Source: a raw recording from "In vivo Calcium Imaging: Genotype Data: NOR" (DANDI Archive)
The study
Male mice of an HIV-1 Tat transgenic line, a model of how this viral protein affects the brain, were imaged with a head-mounted one-photon nVista miniscope. Neuronal calcium activity is compared between Tat(+) mice and Tat(-) controls, without drug treatment.

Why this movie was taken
It is one of many recordings made for that comparison, here a Tat(+) male (Animal#7, 86 days old), 8 min into a novel object recognition session. Left: fluorescence, excitation 475 nm. Right: the same field as dF/F with diffuse background removed, from each pixel's 35th percentile in this clip (black) to +10.3% (white); a neuron shows as a bright spot when its calcium rises, but vessel and lens edges can flicker with movement. The excerpt lasts 59.64 s: 200 frames, about 0.3 s apart, each averaging 3 raw frames taken at 10.01 Hz, so fast events are blurred. Pixels were median-filtered and binned 3x3; rigid motion was corrected (largest shift 0.4 px), bleaching was not. Brain region, indicator, scale and object-contact times are not given; the view may be rotated or mirrored. The clip was not chosen for its content.

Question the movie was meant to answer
Which places in the field change in calcium signal during this minute, when, and are the changes separate or together?

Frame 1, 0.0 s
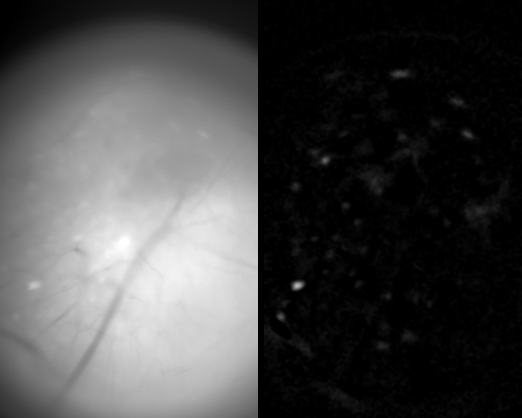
The field is living brain tissue in a behaving mouse, where neurons carrying a fluorescent calcium indicator lie among blood vessels. When a neuron fires, calcium enters through voltage-gated channels and glutamate receptors. The indicator brightens quickly, then dims over one to several seconds as pumps and buffers clear the calcium, how fast depending on the indicator, so a burst leaves a longer glow. In other work, HIV-1 Tat promotes NMDA-receptor phosphorylation, disturbs neuronal calcium and shortens neuronal processes [PMC8415271]. The study asks whether Tat changes activity during object exploration, though one Tat(+) clip without its control cannot show that.

At this moment a sparse set of cells is above its own baseline. The strongest is a compact cell away from the large vessel, near its fine side branches, with weaker cells scattered across the field. Their different strengths suggest separate firing histories, but one frame cannot show timing. The brightest spot in raw fluorescence, beside the large vessel, is nearly silent in dF/F, so its brightness is probably high resting signal or indicator content rather than a current transient; it saturates the raw display, so only dF/F can report on it. The broad hazy patches are probably out-of-focus cells or neuropil. The vessels stay dark because blood absorbs light and carries no indicator.

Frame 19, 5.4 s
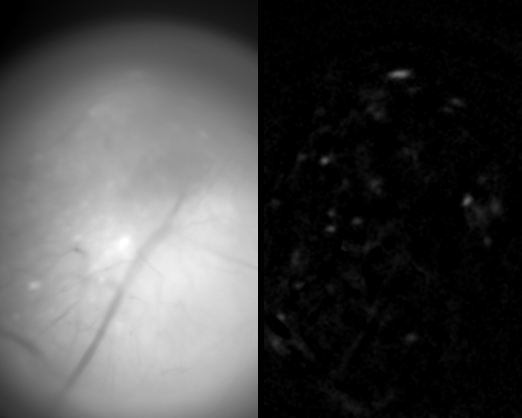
Different neurons take turns being active rather than all rising together. The strongest cell at the start, near the fine side branches, fades smoothly to about a fifth of its starting dF/F by 5.4 s. A steady decline without fresh rises could be slow clearance by the indicator and calcium buffers, or gradually tapering firing. Meanwhile a cell across the large vessel, near its upper end, quiet at first, rises from 3.0 s, peaks near 4.2 s and has begun to dim.

Two close neighbours on the opposite side of the vessel are also out of step: one peaks around 2.4 s while the other is dim, then the second strengthens as the first fades. Such independence argues against shared movement as the cause, and fits each cell responding to its own inputs. The cell near the upper lens margin stays active and strengthens toward the end.

A shared change does run underneath. In raw fluorescence the whole field brightens until about 3 s, then dims by about 2.5% by 5.4 s. The dF/F panel removes this diffuse part, which may be neuropil and out-of-focus cells, blood volume or focus [PMC5871355], or excitation light. Without object-contact times, none of this can be tied to exploration.

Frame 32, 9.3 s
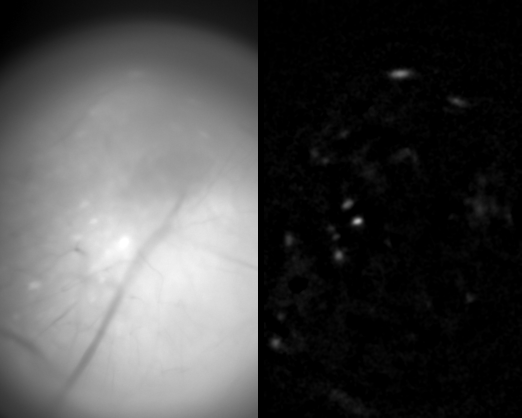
Activity passes to a local group of neurons beside the persistently bright spot, on the side-branch side of the large vessel. One cell there, dim at 5.4 s, climbs steadily and is the field's strongest by 7.2 s, peaking near 9 s. A rise over seconds is probably calcium from repeated spikes arriving faster than the cell can clear it. Two nearby cells on either side of it appear between 7.2 and 8.1 s, and the upper one is still strengthening at 8.7 s. Their close onsets could reflect shared input, but a single coincidence may be chance.

Other neurons quieten meanwhile: a nearby cell bright at 6.0 s falls to about a third by 7.8 s, then rebounds weakly near 8.4 s, and the cell across the vessel's upper end fades over about three seconds. Opposite changes at the same time argue against movement as the cause of these compact signals. The upper lens-margin cell stays active throughout, suggesting sustained firing or slow calcium clearance. So activity of individual cells remains mostly staggered, with some local overlap.

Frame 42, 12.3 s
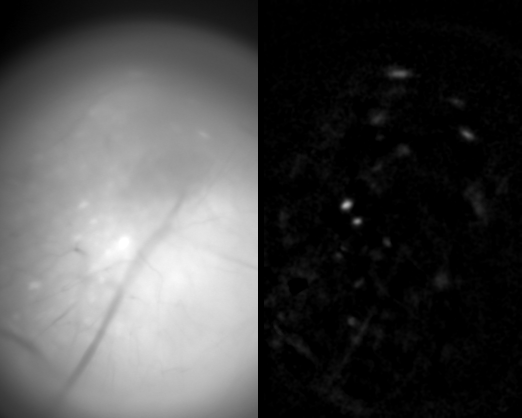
The local group beside the persistently bright spot now shows a handover between two close neighbours. The upper cell climbs steadily and overtakes the lower one by about 11 s, as the lower cell declines slowly from its earlier peak. A third cell in the group, nearer the fine branches, fades to about 40% of its peak. Their close onsets therefore did not lead to matched activity: any shared drive was probably brief, or each cell's own firing and calcium clearance shaped what followed.

Beyond the vessel's upper end, another neuron emerges around 10 s and builds through 12.3 s, also visible in raw fluorescence, while its neighbour nearer the lens margin weakens. The long-active upper lens-margin cell dims slowly too.

A small rise of about 2% appears at the vessel-side edge of the persistently bright spot, while the spot's core barely changes. This is probably a separate cell overlying its margin rather than a response of the spot itself. The whole field brightens in raw fluorescence by more than 1% near 11 s, a diffuse change the dF/F panel removes. Faint lines along vessels probably reflect slight movement or blood-flow changes, so the weak rises near them are uncertain.

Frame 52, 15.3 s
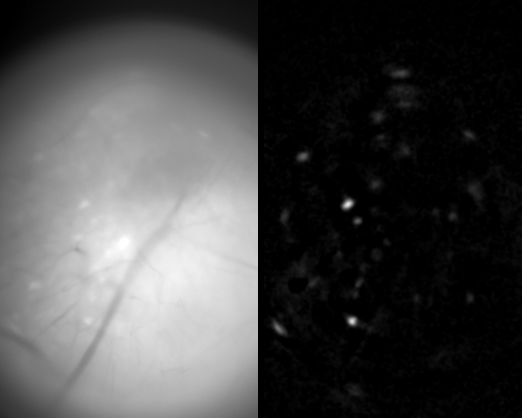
Two neurons brighten at widely separated places and with different time courses. A cell beside the lower part of the large vessel, on its side-branch side, climbs from a weak signal at 12.3 s to one of the field's strongest by 15.3 s. Its slow rise probably reflects calcium accumulating over repeated spikes. Vessel movement is an unlikely cause, because the faint line along the vessel fades while the cell, now clear in raw fluorescence, brightens. The second, far from the vessel on the same side, is the cell that peaked near 2.4 s and briefly near 10.8 s: it climbs again from about 13 s, peaks near 14.4 s and dips. Recurrence at one site with quiet between is good evidence for a real neuron firing in separate bouts.

In the neighbouring pair, the upper cell keeps gaining calcium, reaching a peak near 14.4 s about 70% above its level at 12 s, while the lower keeps declining, so growing and waning activity coexist close together. The neuron beyond the vessel's upper end also fades, as does the small signal at the edge of the persistently bright spot.

An elongated signal beside the second vessel strengthens too, but its position leaves cell or vessel edge undecided.

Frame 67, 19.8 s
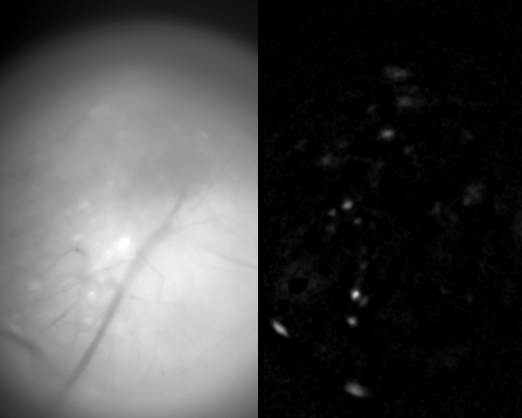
The cells that dominated the last interval are winding down while other neurons take over. The upper cell of the pair and the cell beside the lower vessel both decline smoothly, halving in about 5 s. Declines this regular fit slow clearance of calcium after firing has ended, though tapering firing could contribute. Just above the latter, a cell brightens by 16.2 s, dims by 17.4–18.3 s, then rises again to become the brightest compact cell at 19.8 s, now also clear in raw fluorescence. It probably fired two separate bursts. Its neighbour declines throughout, so shared movement or haze cannot easily explain this rebound.

Farther from the vessel, one cell fades as a close neighbour rises, peaks around 17.4–18.3 s and wanes. Across the vessel's upper end, the cell active near 4 s has a second transient, peaking near 17.4 s. Another neuron, nearer the upper lens margin, emerges by 18.3 s and persists.

Two elongated signals, one beside the second vessel and one near the large vessel's lower end, stay high or build smoothly, as sustained activity would, though a vessel-edge or focus change remains possible. From about 18.3 to 20 s the whole field dims slightly in raw fluorescence, a diffuse change separate from these cells.

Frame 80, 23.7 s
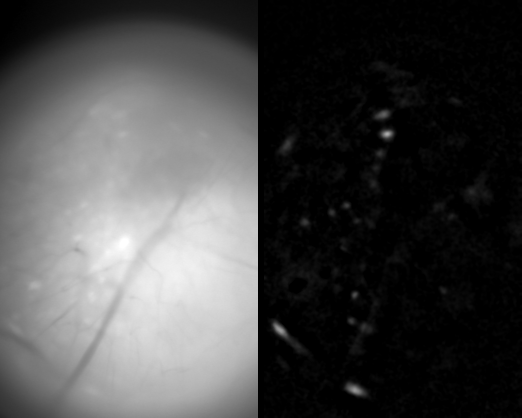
Activity shifts from the cells beside the lower vessel to neurons beyond its upper end. The cell that had rebounded by 19.8 s now dims steadily over about four seconds, so its second burst has probably ended and calcium is being cleared. Meanwhile a neuron beyond the vessel's upper end, already active, strengthens gradually to become the brightest compact cell. Its neighbour toward the lens margin emerges by 22.5 s and builds to 23.7 s. This staggered recruitment could reflect partly shared input, but their different onsets argue against a single synchronous event.

In the mid-field pair, one cell fades while its neighbour brightens by 20.4 s, then wanes. Another cell appears farther from the vessel only at about 23.4 s. Near the fine side branches, the neuron that led at the start stops its long decline and begins to regain calcium from about 22 s in raw fluorescence, though it is still below its dF/F baseline.

The elongated signal beside the second vessel holds a smooth plateau that does not follow the field's small shifts, so a blurred cell is likelier than movement. Its faint extension along the vessel is less certain, because a line returns along the large vessel at the same time. A new oblique signal near the side lens margin builds slowly.

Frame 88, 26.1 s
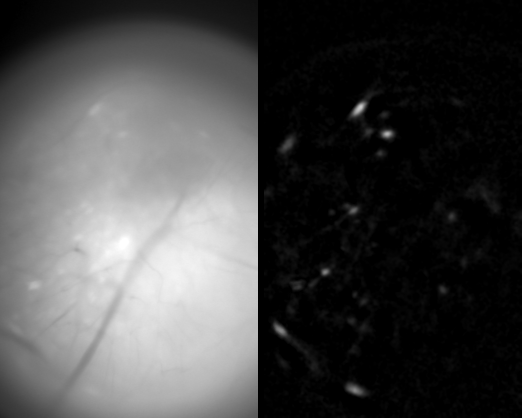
A neuron near the upper lens margin joins the active group beyond the large vessel's upper end. Barely visible at 24.0 s, it is clear by 24.6 s and climbs for over a second to rival the group's steady bright cell, now clear in raw fluorescence too. This probably reflects continuing spikes adding calcium. A weaker cell between them appears at about the same time, while the neighbour that built until 23.7 s fades. Recruitment and decline side by side again favour partly separate inputs.

Across the large vessel, another neuron peaks around 24.9–25.2 s and wanes slightly. The distant cell that appeared near 23.4 s has mostly faded by 24.6 s, fitting a brief event.

Near the fine side branches, a compact cell emerges by 25.2 s and strengthens, but thin lines there and a faint lens-edge arc suggest slight movement contributes. Its neighbour, the neuron strongest at the start, crosses back above its dF/F baseline at 25.8 s, so its calcium has been rising for several seconds. The stretched marginal signals all run roughly along the lens edge, so off-axis blur could be elongating real cells.

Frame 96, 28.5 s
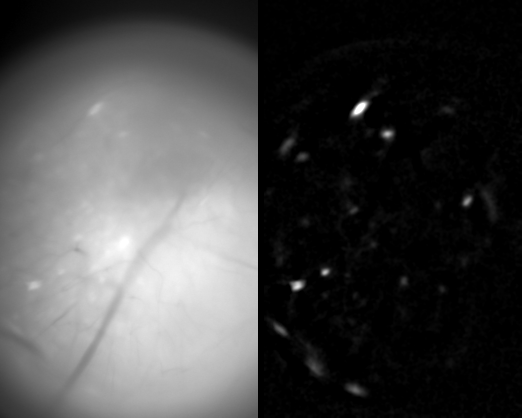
The neuron near the upper lens margin keeps strengthening and becomes the brightest in the field, at the dF/F display ceiling. Its climb now spans nearly four seconds, probably because repeated spikes add calcium faster than it is cleared. The steady bright cell beside it barely changes and the weak cells around it fade, so the group is not rising together.

Near the fine side branches, the compact cell peaks around 27.0–27.6 s and then eases. Its neighbour, the neuron that led at the start and was faint and streaky at 26.1 s, keeps climbing to overtake it by 28.5 s. The thin lines there fade as this neighbour grows, so movement alone is an unlikely cause.

Across the large vessel, activity passes from one neuron, almost gone by 27.6 s, to another that emerges at 27.0 s and builds, its third transient of the clip. Two more weak cells, far apart, are visible by 28.2 s. Their similar onsets may be chance.

Along the second vessel, one elongated signal weakens as a patch farther along brightens, which suggests separate sources, though a vessel-edge shift remains possible.

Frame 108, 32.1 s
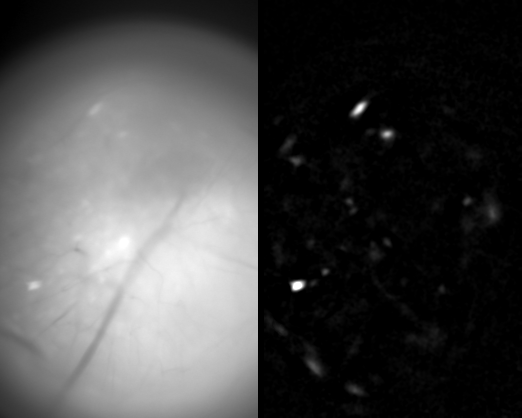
The two strongest neurons now diverge: the one near the fine side branches keeps gaining calcium and becomes the brightest compact cell, while the upper lens-margin cell slowly declines from a peak near 28.5 s. The branch cell's dF/F reaches the display ceiling by about 30 s, but raw fluorescence shows it still climbing through 32.1 s, so it is probably still firing. Its close neighbour fades over the same period, arguing against movement or shared haze. The steady cell below the lens-margin neuron barely changes.

Across the large vessel, the neuron that built until about 28.8 s loses more than half its signal, while a diffuse patch beside it, nearer the field edge, strengthens. The patch is probably out-of-focus cells or neuropil. In mid-field, the upper cell of the earlier pair rises again to about 30–30.6 s, then wanes, while a small signal touching it declines slowly throughout, so they are probably separate sources. A cell far from the vessel has another brief transient, peaking near 29.4 s.

Weak signals appear by 30.3 s beside the persistently bright spot and overlying its vessel-side edge. A thin curved line and a broad haze across the lower vessel follow, so slight tissue or vessel movement may contribute there.

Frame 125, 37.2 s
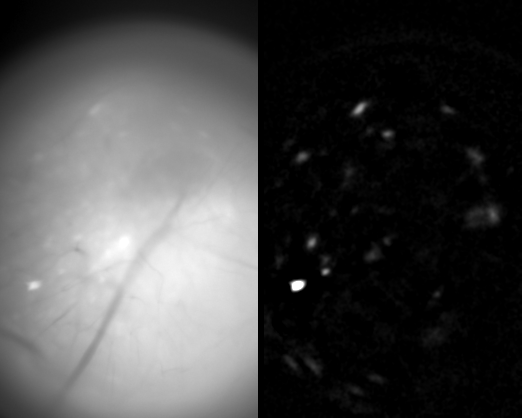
The neuron near the fine side branches keeps gaining calcium while the upper lens-margin cell and its steady companion slowly wane. Its dF/F sits at the display ceiling, but in raw fluorescence it climbs from about 23% to 32% above its surroundings by 37.2 s. A climb still going after about fifteen seconds means calcium is entering faster than it is cleared, probably through prolonged firing.

Across the large vessel, an upper-margin cell emerges by 33.9 s, strengthens through about 35 s, then eases. A diffuse patch below it builds over the same seconds and persists, perhaps reflecting out-of-focus cells that share some input.

Between 36.3 and 37.2 s, three compact signals on the side-branch side brighten together. One is the branch cell's neighbour, which had dimmed and now rebounds, probably with a new burst. A cell farther from the vessel also rises again over the same second. Shared input could explain this local overlap, but so could chance. The decline elsewhere argues against all cells rising together.

The thin curved line fades as these cells rise, so the movement it may mark is an unlikely cause. The weak signal overlying the edge of the persistently bright spot wanes by 37.2 s.

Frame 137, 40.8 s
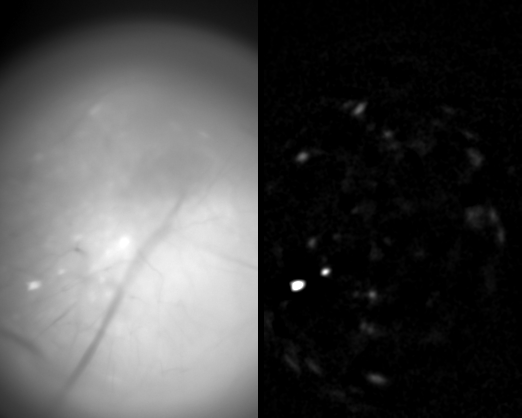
The strong branch neuron passes its peak near 38.4 s, about 34% above its surroundings in raw fluorescence, and by 40.8 s has lost about a seventh of that. The turn from steady rise to smooth decline suggests its long firing bout ended or slowed, although the dF/F display, still at its ceiling, hides it. The brief overlap on the side-branch side also breaks up. The branch cell's neighbour gains calcium until about 39.6 s, becoming distinct in raw fluorescence, then starts to ease. Another compact cell just above them fades steadily. Far from the vessel, the recurrently active cell peaks near 38.7 s and declines, its fourth large transient.

The upper lens-margin cell and its companion continue to wane, though a faint signal emerges beside the former by 39.0 s. Across the large vessel, the diffuse patch dims while a thin streak forms along the lens edge, where movement could contribute.

Beside the lower vessel, two small adjacent signals appear by 39.0 s. One then weakens as the other strengthens by 40.8 s, suggesting separate cells. A hazier signal on the vessel itself is less certain, since faint lines appear nearby at 40.2 s. Near the vessel's lower end, one elongated signal brightens as its neighbour fades, which favours distinct, blurred cells over a common shift.

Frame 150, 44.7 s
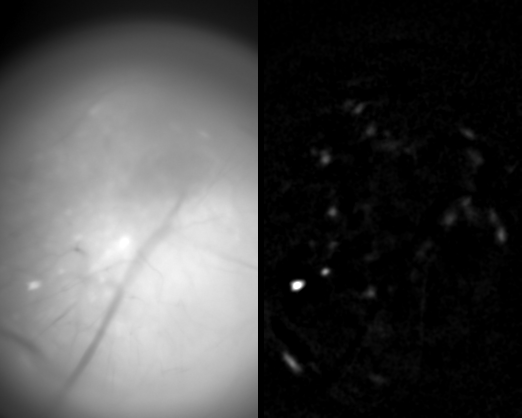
The neurons near the fine side branches are past their peak, while new cells start up elsewhere. The branch cell's neighbour dims steadily over four seconds, as expected if its burst has ended and calcium is being cleared. The branch cell itself keeps declining in raw fluorescence, to about a third below its peak by 44.7 s, even though its dF/F still sits at the display ceiling.

Beyond the large vessel's upper end, the lens-margin cell keeps waning and its companion is almost gone by 44.7 s, while a cell right beside that companion appears by 42.0 s and outlasts it. Far from the vessel, the recurrently active cell fades too. A close neighbour rises by 42.0 s, peaks near 42.3 s and wanes as a third cell touching it emerges from 43.5 s, a handover that changes the outline of their joint signal. In mid-field, a compact cell rises only at 44.1–44.7 s.

The elongated signal beside the second vessel climbs from 42.0 s as its neighbour fades, fitting a blurred cell. From about 43.5 s, however, fine detail softens slightly across the field, and a dark band and faint lines appear along vessels, so slight movement or a focus shift makes the late reshaping of the diffuse patch across the large vessel uncertain.

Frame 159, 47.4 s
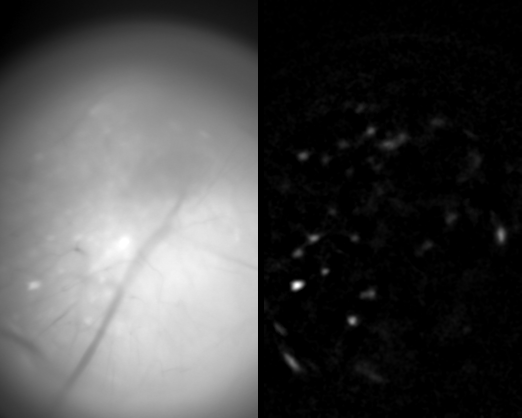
Activity moves on to new cells while the branch cell and its neighbour keep clearing calcium. The branch cell is now at about half its peak height in raw fluorescence, and its dF/F just leaves the display ceiling. A neuron on the side-branch side of the lower vessel, which fired near 15 s, is faint at 45.6 s and climbs steadily to become one of the brightest compact cells by 47.4 s, now also clear in raw fluorescence, probably through repeated spikes. Far from the vessel, the recurrently active cell returns by 45.6 s, peaks around 46.5 s and eases, as its immediate neighbour dims, again suggesting separate inputs. The mid-field cell that rose at 44.7 s fades.

Across the large vessel, the reshaped patch resolves into compact sources at sites active earlier: the smaller fades by 46.2 s, while the larger lasts past 46.8 s, after the faint lines there have gone, so both are probably neurons. The source at the side lens margin keeps building.

Near the fine branches, two cells emerge between 46.2 and 46.8 s and strengthen. A thin line joins them by 47.4 s, and a faint curved line passes nearby, so slight movement may contribute, or the joining line may be a cell process.

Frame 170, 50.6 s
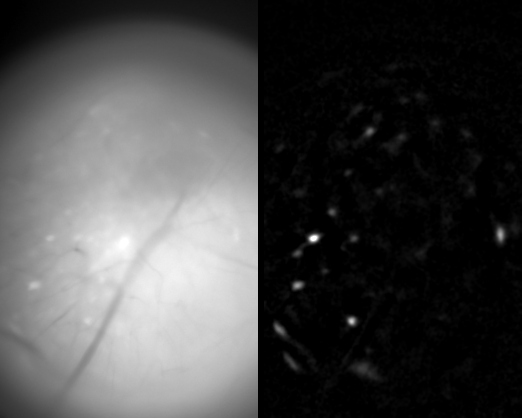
The long-active neuron near the fine side branches continues clearing its calcium, while a nearby cell takes over. Its smooth decline, now visible in dF/F as well, shows no fresh rise, so its prolonged bout has probably ended and the lasting glow is mostly slow clearance. Over the same seconds, one of the two recently emerged cells climbs to become the field's brightest, now distinct in raw fluorescence, probably through continued spiking. Its close partner instead peaks near 48.0 s and fades, then starts to rise again at 50.6 s. The thin line joining the two persists while they change in opposite directions, so movement alone cannot explain them; the line could be a cell process or vessel edge.

Just beyond, another neuron brightens from 48.6 s, peaks around 49.2–49.5 s and eases. The cell beside the lower vessel rises until about 49.5 s, then begins to decline.

Across the large vessel, one hazy patch fades as another builds, then wanes by 50.6 s, and the compact source at the side lens margin is now among the field's strongest. Along the second vessel, one elongated signal strengthens while its neighbour weakens. That favours separate sources, but a faint line along the large vessel at 50.6 s keeps slight movement possible.

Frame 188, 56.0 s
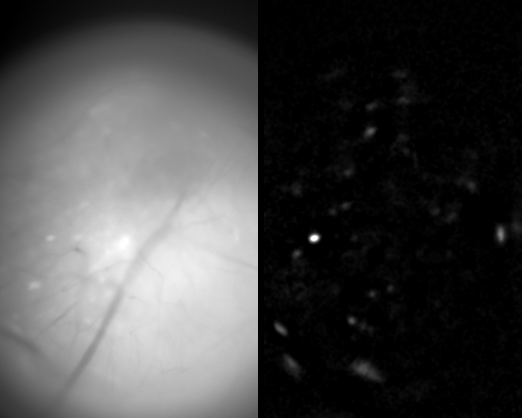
Activity narrows toward one dominant neuron as the cells around it clear calcium. The cell that took over near the fine side branches sits at or near the display ceiling, but raw fluorescence shows it climbing until about 53 s and then falling by about a fifth by 56.0 s, so its firing has probably stopped or slowed. The former long-active cell fades almost to baseline in dF/F by 56.0 s but remains visible in raw fluorescence, where some excess calcium and a high resting signal both contribute. The cell beside the lower vessel declines smoothly, halving in about 4 s, as slow clearance would produce.

Brief events continue around them. The dominant cell's close neighbour and a cell nearer the persistently bright spot jump together at 50.6–51.2 s, having also brightened within a second of each other at 47–48 s. A shared input is possible. Slight movement occurs at that moment, but their decay over seconds fits calcium better. A cell just above the lower-vessel neuron appears by 51.5 s, peaks near 52.4 s and wanes. Farther up, one cell dims while its neighbour emerges by 54.2 s, again suggesting separate inputs. The side lens-margin cell and the patch near the vessel's lower end persist, so not every source quietens.

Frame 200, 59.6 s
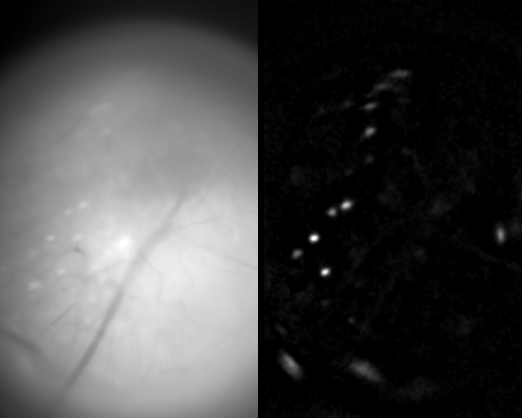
Activity widens again from the single dominant neuron to a cluster of cells on the side-branch side of the large vessel, recruited one after another. The former long-active cell's neighbour, in its third bout, reappears at 56.6 s, climbs to rival the dominant cell by 59.0 s, now clear in raw fluorescence, then eases slightly, probably as a two-second spike train ends. The dominant cell itself keeps slowly losing calcium in raw fluorescence. Farther up, one cell of a pair builds from about 56.3 s, but its immediate neighbour rises only from 59.0 s. The dominant cell's weak partner rebounds later still, by 59.6 s. These staggered onsets favour separate inputs, though some shared drive could explain the final overlap.

The lower-vessel neuron meanwhile fades almost to baseline. Beside the second vessel, one elongated signal dims as the other brightens, again suggesting distinct sources. A line along the large vessel at 58.4 s marks slight movement, but the compact cells rise before and after it.

Across the minute, compact calcium changes are mostly separate, with brief local overlaps. The raw fluorescence also rises and falls together across the field by up to about 3%, again dimming from about 55.5 to 58 s, and the dF/F panel removes that part, so a diffuse shared signal cannot be ruled out.

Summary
Neurons carrying a calcium indicator brighten when spikes let calcium in and dim as pumps and buffers clear it. In this Tat(+) mouse, a changing minority of cells was active, in relays: of 32 strong sources traced, between 4 and 14 were up at once. A neuron near the fine side branches led at 0 s and faded. A group beside the persistently bright spot led from 7 to 15 s, then cells beside the lower vessel until about 20 s. Neurons beyond the vessel's upper end followed, peaking near 28.5 s.

The side-branch neuron began to rise again near 22 s, peaked near 38 s in raw fluorescence and then declined smoothly for the rest of the clip. Another cell took over from about 50 s and peaked near 53 s. By 59.6 s several cells on the same side were active, some at sites already bright earlier. Rises over seconds probably reflect repeated spikes. Declines were smooth, halving in about 2 to 13 s, so much of the lasting glow is probably slow clearance.

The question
Mostly answered for compact sites. They lie mainly on the side-branch side of the large vessel and beyond its upper end, with others across it and blurred sources along the lens margin. Their changes are mostly separate: the traces' average correlation was close to zero, no different from time-shifted traces. Local overlaps occurred around 7–8, 36–37, 50–51 and 59 s. Beneath them, raw fluorescence over the whole field rose and fell together by up to about 3%, for example dimming 2.5% between 3 and 5.4 s. The dF/F panel removes this, and its cause (neuropil, blood, focus or light) is unknown. Hazy patches, signals along vessels and lens-edge streaks remain uncertain. Averaging hides fast synchrony, and without contact times or matched groups, nothing here links activity to objects or to Tat.

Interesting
1. The side-branch neuron took about 16 s to rise and still had not cleared 20 s later. Its dip below baseline near 15 s was the tail of its first decline. Slow decays also appear in a Tat(-) control clip, so they are not evidence of a Tat effect; indicator kinetics or buffering is likelier. Confidence is high for the shape, moderate for the cause. Record spikes alongside, and compare decay times across all mice.

2. Some sites fired repeatedly: one far from the vessel peaked near 2.4, 14.4, 29, 39 and 46.5 s. Close neighbours often handed over activity, but no more than chance would give here. Confidence is high for recurrence and low for local inhibition. Test with whole-session demixed traces aligned to behaviour.

3. The persistently bright spot's core barely changed; the small rises near 12 and 35 s lay at its edge. It may be an indicator-rich cell, a stressed cell with high resting calcium, or several blurred cells. Confidence is low. Follow it across days, then use two-photon imaging and histology.

